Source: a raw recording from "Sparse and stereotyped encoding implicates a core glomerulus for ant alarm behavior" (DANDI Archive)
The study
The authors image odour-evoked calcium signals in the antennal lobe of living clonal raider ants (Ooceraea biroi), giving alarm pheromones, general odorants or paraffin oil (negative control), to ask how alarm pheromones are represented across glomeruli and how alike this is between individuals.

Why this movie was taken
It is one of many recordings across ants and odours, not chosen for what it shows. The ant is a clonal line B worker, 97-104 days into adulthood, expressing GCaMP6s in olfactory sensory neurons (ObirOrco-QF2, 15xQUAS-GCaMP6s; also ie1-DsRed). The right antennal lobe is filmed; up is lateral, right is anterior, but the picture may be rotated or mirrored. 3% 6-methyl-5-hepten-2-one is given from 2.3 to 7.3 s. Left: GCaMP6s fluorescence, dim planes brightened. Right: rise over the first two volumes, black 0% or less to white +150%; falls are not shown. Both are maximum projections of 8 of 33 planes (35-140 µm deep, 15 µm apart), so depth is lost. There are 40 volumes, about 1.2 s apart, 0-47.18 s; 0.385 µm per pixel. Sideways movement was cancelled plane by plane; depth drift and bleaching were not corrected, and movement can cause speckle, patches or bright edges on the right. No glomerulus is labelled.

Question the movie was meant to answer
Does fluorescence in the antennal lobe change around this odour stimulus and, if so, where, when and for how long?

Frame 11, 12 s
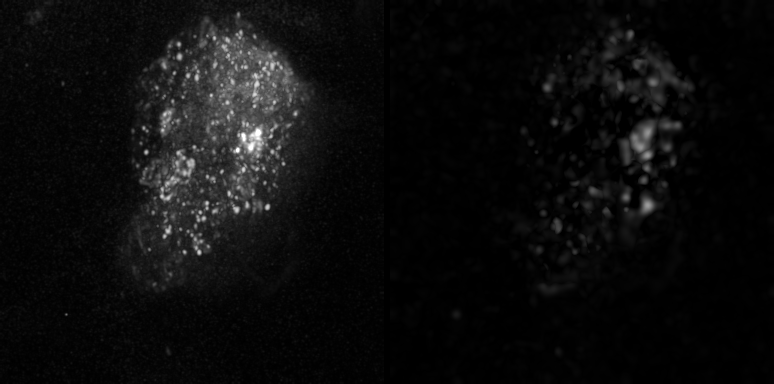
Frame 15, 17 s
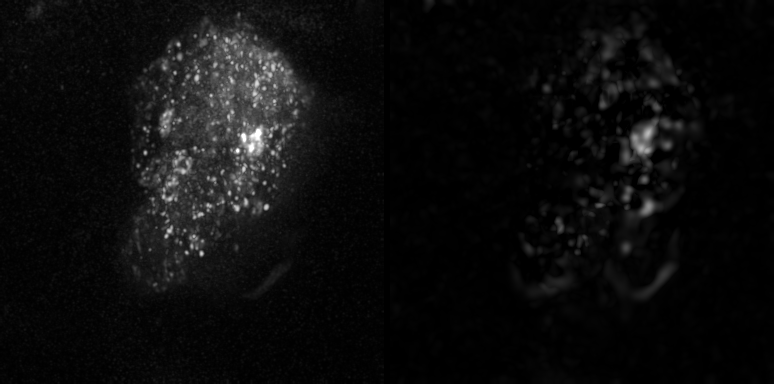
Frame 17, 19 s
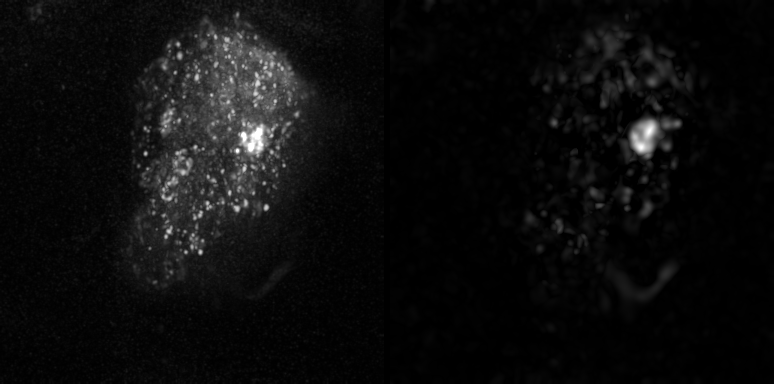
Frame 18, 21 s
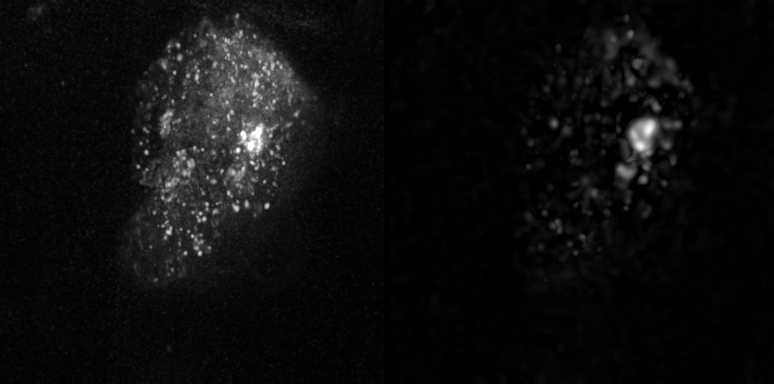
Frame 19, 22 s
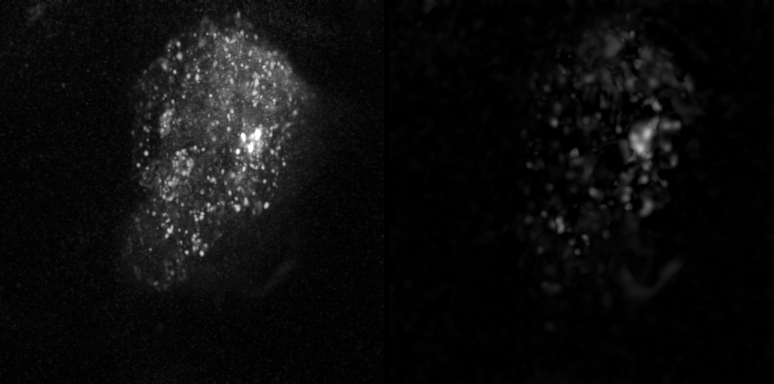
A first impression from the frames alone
One probable glomerulus gains signal after the odour and stays raised for about 35 s. Seen: a compact area fills in at 12-13 s, steps up at 19 s, is brightest at 27 s and is still raised at 47 s. Its internal bright spots keep their arrangement through repeated depth shifts, and most of the lobe does not follow it. Known: GCaMP6s would clear within seconds if firing stopped, so real calcium would need continued or renewed input. Inference: one receptor-defined set of sensory axons may be firing in slow bouts, either spontaneously or under lingering ketone or weak inhibition. The notes mention matching fluctuations in other recordings from this ant, which favour spontaneous activity. A lasting depth offset from a two-volume baseline could still contribute.

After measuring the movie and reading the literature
One smell-centre spot brightens and stays bright
In one recording of a live ant's smell centre, one small round spot brightens over about 20 seconds from the end of a 5-second puff of alarm odour and is still brighter than at the start 40 seconds after the puff; focus drift probably does not explain all of it, and whether the odour or the nerve cells' own slow activity causes it is untested.

What cannot be tested comes first. There is no odour-free or paraffin movie, no raw stack, no calcium-insensitive marker and no trial order, so the cause stays open.

Axons of smell neurons sharing a receptor gather in one glomerulus. In this one movie, one round area about 10 um across begins to brighten at about 7 s, as the odour ends, reaches 1.6 times its start at 13 s and 1.8 times at 27 s, and is still 1.4 times at the end, while its surround dims. None of 658 control areas exceeds 1.17. Never-clipped pixels rise too.

Focus is the main technical rival. The tissue flips between two positions, and the rise is visible at each. Best-matched early and late frames still differ 1.5- to 1.7-fold, and the area ranks first of 429 in a matched scan. Against this, no strictly matched early/late pair exists, the best ones then give only about 1.34 in a larger area, and the inner pattern differs in frames 1-2. A maximum over 8 sparse planes could therefore have added to the rise, and steps after 19 s are partly focus. I put a real, lasting rise at 85%; 'slow bouts' of firing are not supported.

On cause, odour and spontaneous drift are about equal. For odour: relative to its surround, one prominent glomerulus rises in 4 of 4 ketone movies from three ants and in 0 of 2 4-methyl-3-heptanone movies, and the onset roughly fits the laboratory's analysis window. Against: those glomeruli were chosen after looking; p is 1/15; correspondence between ants is unknown; the same-ant repeat is nearly flat in absolute brightness and rises later; the comparison glomeruli began half clipped; and blind scans find other areas rising about 1.3-fold in the 4-methyl-3-heptanone movies too. For drift: dim starts rise and bright starts do not (rank correlation about -0.89, n = 6), and the same glomerulus fades through a whole recording in the same ant.

The nearest paper I opened, PMC11265976, uses the same protocol and plots whole-trial traces, but the passages read do not describe this. Spontaneous slow events are known in this ant's pupae, and prolonged responses in fly axons, ending within 20 s. The source paper was unavailable and may plot it. What may be new is only the length of the raised signal, seen in one movie. Raw stacks with paraffin trials and trial order would decide.

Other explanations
Depth offset from the baseline, about 12%. For: no strictly matched early/late pairs; inner spot pattern differs in f1-2; steps follow the arc. Against: rise from f3-6 at about the same arc position; best-available matched pairs still rise; other areas do not.
Projection: the film is a maximum over 8 planes 15 um apart, with dim planes brightened up to 5-fold. A shift of a few um could bring another slice of a glomerulus into a kept plane and imitate a rise; only raw stacks exclude this. Two-volume baseline: affects the right panel and f1-2 ratios; the left panel rises from f3-6 too.
Display scaling or splicing, under 2%: left background steady at 6.1-6.6; never-clipped pixels rise.
Bleaching: wrong sign here, may add to the fall in 4-methyl-3-heptanone.
Firing bouts: not supported; late steps are coupled to focus.
Inhibition then rebound: weak; dips in 2 of 4 ketone movies (0.90, 0.94), none in the main one.
Ceiling in comparison movies: 56% and 50% clipped at the start; never-clipped pixels fall to 0.68 and 0.81, but are the dimmer edge.
Movement: the peak of rec_16002660 at f28 coincides with a surround drop to about 0.8 and is partly movement.

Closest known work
PMC11265976 (opened, passages; nearest): same line, protocol and lab, adult ants, whole-trial glomerular traces. Differs: other alarm compounds; passages read mention neither a 40 s response nor slow spontaneous change. Left as possibly new: only the length of the raised signal, in 1 movie.
PMC13733831 (opened; abstract only available): spontaneous, slow calcium events in sensory neurons of clonal raider ant pupae. Differs: development, not adult.
PMC5960692 (opened, passages): fly receptor axons give on, off and prolonged responses (25, 44, 27%), but positive responses reached baseline within a 20 s recording. Differs: shorter.
PMC5988719 (opened, passages): fly larval receptor neurons have Orco-dependent activity before stimuli. Differs: ex vivo larva, not slow drift.
PMC10334690 (tried, not available): source paper, most likely to show this.
PMC4994068, PMC3499765 (search abstracts only): sustained and receptor-dependent dynamics in flies.

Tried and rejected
Whole-lobe brightening: rejected, lobe and ring fall to about 0.88.
Focus as the whole cause: judged unlikely, not excluded.
Clipping as the cause: rejected.
Spots inside the area rising independently: not usable, three of four reach the clipping limit.
Paper-style window scan (f9-14 over f1-5): this area is not in the main movie's top three (1.46-1.51, with speckle and edges elsewhere), and no transient responder could time odour arrival.
Same-ant registration: low correlation (0.41, 0.37, after searching many shifts), but two methods agree within about 1 px and the bright patch is visibly in place.
First pick in rec_16002462 was a dim neighbour (1.25); replaced by the bright glomerulus registered to rec_16002660 (r 0.67), flat at 0.94. This choice favours the odour contrast and is declared.
My earlier statement of perfect rank order between starting level and change was wrong; it is about -0.89.

